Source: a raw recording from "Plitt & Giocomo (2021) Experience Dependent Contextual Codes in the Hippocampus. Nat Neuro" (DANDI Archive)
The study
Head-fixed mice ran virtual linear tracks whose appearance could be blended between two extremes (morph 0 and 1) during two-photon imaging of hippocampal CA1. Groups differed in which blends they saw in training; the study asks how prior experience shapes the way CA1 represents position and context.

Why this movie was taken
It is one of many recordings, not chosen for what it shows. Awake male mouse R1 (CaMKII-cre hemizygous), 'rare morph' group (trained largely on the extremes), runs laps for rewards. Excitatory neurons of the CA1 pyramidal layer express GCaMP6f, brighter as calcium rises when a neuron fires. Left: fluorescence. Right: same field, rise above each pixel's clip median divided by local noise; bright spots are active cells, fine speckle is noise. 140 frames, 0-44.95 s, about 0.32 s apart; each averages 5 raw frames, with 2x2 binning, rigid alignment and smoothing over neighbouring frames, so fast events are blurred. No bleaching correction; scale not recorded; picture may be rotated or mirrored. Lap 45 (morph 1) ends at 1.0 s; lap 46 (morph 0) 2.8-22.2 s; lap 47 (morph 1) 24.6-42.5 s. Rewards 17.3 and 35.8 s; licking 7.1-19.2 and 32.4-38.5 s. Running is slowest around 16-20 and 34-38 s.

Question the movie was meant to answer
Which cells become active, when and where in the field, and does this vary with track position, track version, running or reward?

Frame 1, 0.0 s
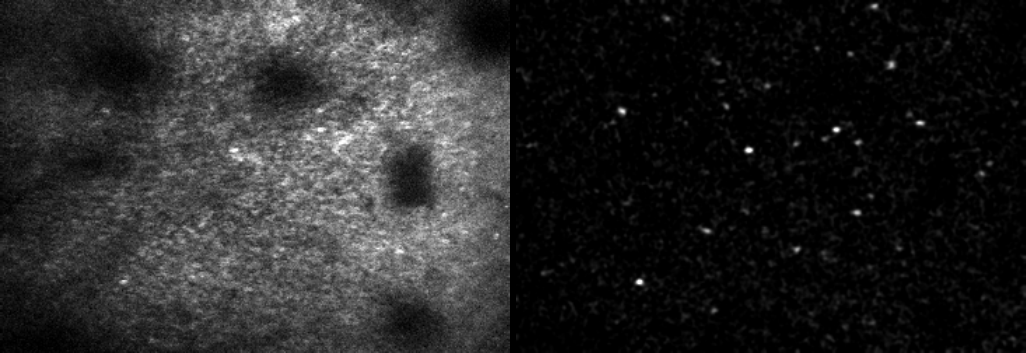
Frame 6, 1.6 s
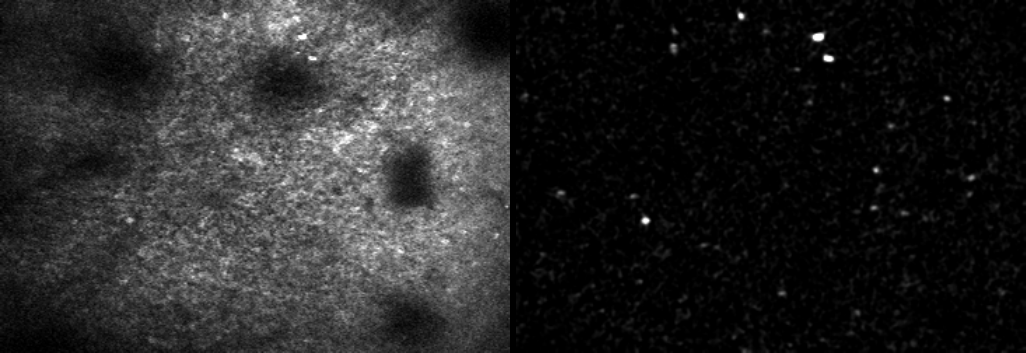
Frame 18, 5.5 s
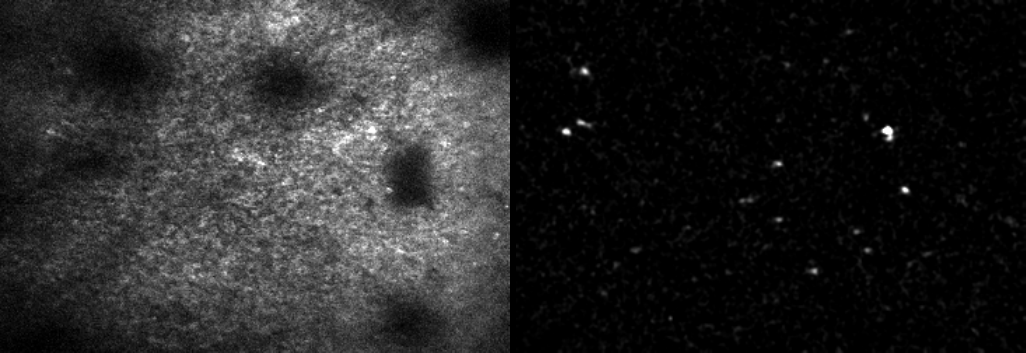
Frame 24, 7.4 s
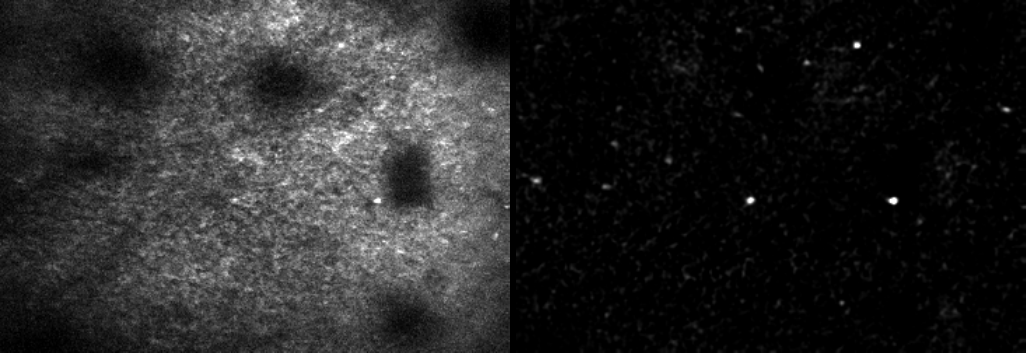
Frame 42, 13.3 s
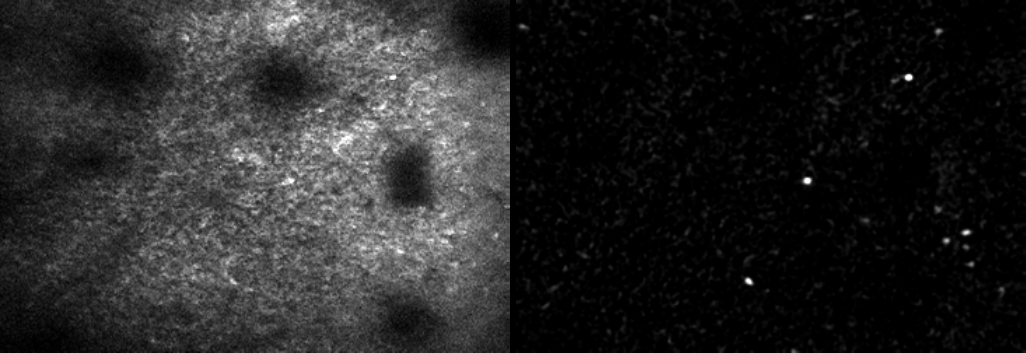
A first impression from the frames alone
The gap between laps has its own recurring cell sequence. The sheets show individual cells returning at similar delays: one is active at 2.3, 23.9, 43.7 and 45.0 s, another near the upper margin at 2.3, 23.9 and 43.7 s, and a third is strong at 2.3, clear at 23.9 and faint at 43.7 s. The notes count ten of seventeen gap cells returning after lap 47. The background treats the gap as a break, yet CA1 orders cells through it. Time since lap end, distance run, the scene change or a motor routine could each drive this.

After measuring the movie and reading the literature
Same cells fire after different virtual tracks
In the break of about two seconds after each virtual lap, a small set of mouse hippocampal cells fired again even when the two laps just run looked different and had engaged unrelated cells, though a fixed firing order was clear in only some of the comparisons.

What is not shown comes first. Clips of 45 s with three gaps cannot say whether elapsed time, distance run or the screen change drives these cells; one pair of laps favours time, another distance. A fixed order held in 7 of 12 gap pairs overall and 3 of 8 after opposite tracks, so 'sequence' is too strong as a general claim.

The recurrence itself is real. Two of the three named cells return in all three gaps and the third in two. Of about 20 cells active per gap, 3-6 return in another, where control windows average at most 0.07. In the main movie 3 of 3 gap pairs beat circularly shifted traces; with three further movies from two more mice it is 12 of 12, or 11 of 12 in the raw panel. Two frequent-morph movies show no joint recurrence, with too few cells to count as absence.

Processing is an unlikely cause. The result survives in the left panel, which has no median subtraction or noise scaling, and after merging ROIs closer than 14 pixels. Averaging five frames and smoothing blur neighbouring frames but cannot link gaps 20 s apart; they do limit the order test. Alignment or focus shifts would have to move individual cells at particular delays. The excerpt could be a favourable stretch, since it holds only three gaps, the last cut off at 45 s.

The interesting part is the contrast with the track. Opposite-morph laps are uncorrelated at matched positions; same-morph laps reach 0.46-0.51 in R2, though only 0.04 in R3. Similarity after opposite-morph laps is about zero before lap end and higher at 0.9-2.0 s after it in 8 of 8 pairs (0.07-0.32, weakest in R3). It is back near zero by 3-4 s in 6 of 7; the exception precedes two laps of the same morph. After same-morph laps the match already exists before the end, so part continues the track code.

In R2's 10.8 s wait the pattern came at its usual delay and stopped within 3 s while the mouse kept running. R3's wait points the same way but is weak (p=0.18; raw panel 0.03). Nothing matched the next lap's start in either. This disfavours a steady blank-screen state and lap-start anchoring, firmly in one mouse only.

The source paper could not be opened. The nearest paper opened, from the same lab, already images CA1 through a teleport period and finds sequences extending into it, and Sun et al. join two orthogonal tracks through a dark teleport. This is a new case of a known kind. Left as new is the cell-level sharing after opposite tracks, and its run-out during a long wait.

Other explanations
1. Scene-offset response (screen change at lap end): compatible with everything seen; staggered, forward-ordered firing in 7 of 12 pairs mildly disfavours one synchronous response, the 5 failures do not. About 0.3 as the driver.
2. Running speed or motor routine: in the main movie fast running at 4-5 s (about 50 cm/s) does not resemble the gap pattern (-0.06 to -0.07; 0.20 at 3-4 s for two of three templates is carry-over from the gap); in R2's timeout the mouse keeps running while the pattern ends. A brief stereotyped act at lap end is not excluded. About 0.12.
3. End-of-track fields plus slow calcium decay: explains part of same-morph pairs, not the opposite-morph rise. About 0.1.
4. Reward-relative or cyclic code: R2 and R3 missed-reward gaps match rewarded ones more weakly; not tested. About 0.1.
5. Anchoring to the next lap's start: no match in R2 or R3 timeouts, which argues against it, on one timeout per mouse. About 0.03.
6. Movement, focus or processing: see full report. About 0.05.

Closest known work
Nearest: PMC12229899 (Sosa, Plitt & Giocomo 2025; opened). Same lab and method; CA1 imaged through a variable teleport period, place cells re-identified including tunnel and jitter, reward-relative sequences extending sparsely into it (Extended Data Fig. 5, not viewable), some track-relative cells shared across environments. Differs: anchored to reward and track edges; the passages read have no lap-end aligned comparison of the gap between two remapped tracks.
PMC11964937 (Sun et al. 2025; opened). Two tracks become orthogonal in CA1 and activity in a 2 s dark teleport closes the ring-like trajectory, so a gap state linked to both tracks is already implied. Differs: fixed gap, embedding, no long wait in the passages read.
PMC3964823 (time-locked CA1 sequences bridging paired stimuli): opening only; not opened.
PMC10120768 (opened): no intertrial intervals. PMC13228374 (opened): separate light and dark maps.
Left as new: the cell-level rise in similarity from about zero after opposite-track laps, and in one mouse its end within 3 s of an 11 s wait. Classic time-cell and run-sequence papers are recalled, not opened.

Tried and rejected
'Ten of seventeen' cells: not reproduced. Cell B at 23.9 s: rejected. A general 'sequence': narrowed, since order fails in 5 of 12 pairs and Spearman is -0.14 and 0.20 in rec_15970458. Lap-end anchoring in both timeouts: narrowed to R2 (R3 p=0.18 right, 0.03 raw). Earlier figures of 0.3-0.46 for the opposite-track rise used a 3x3-frame maximum and are replaced by exact-lag values of 0.07-0.32. Lap-start anchoring: no match. Time versus distance: inconclusive. R3 gap 1 v 2 is weak throughout: 2 of 19 cells against 1.0 by chance, raw-panel p=0.11. Frequent-morph movies: uninformative. Searches 13, 18, 19, 21 and 22 gave little of use.

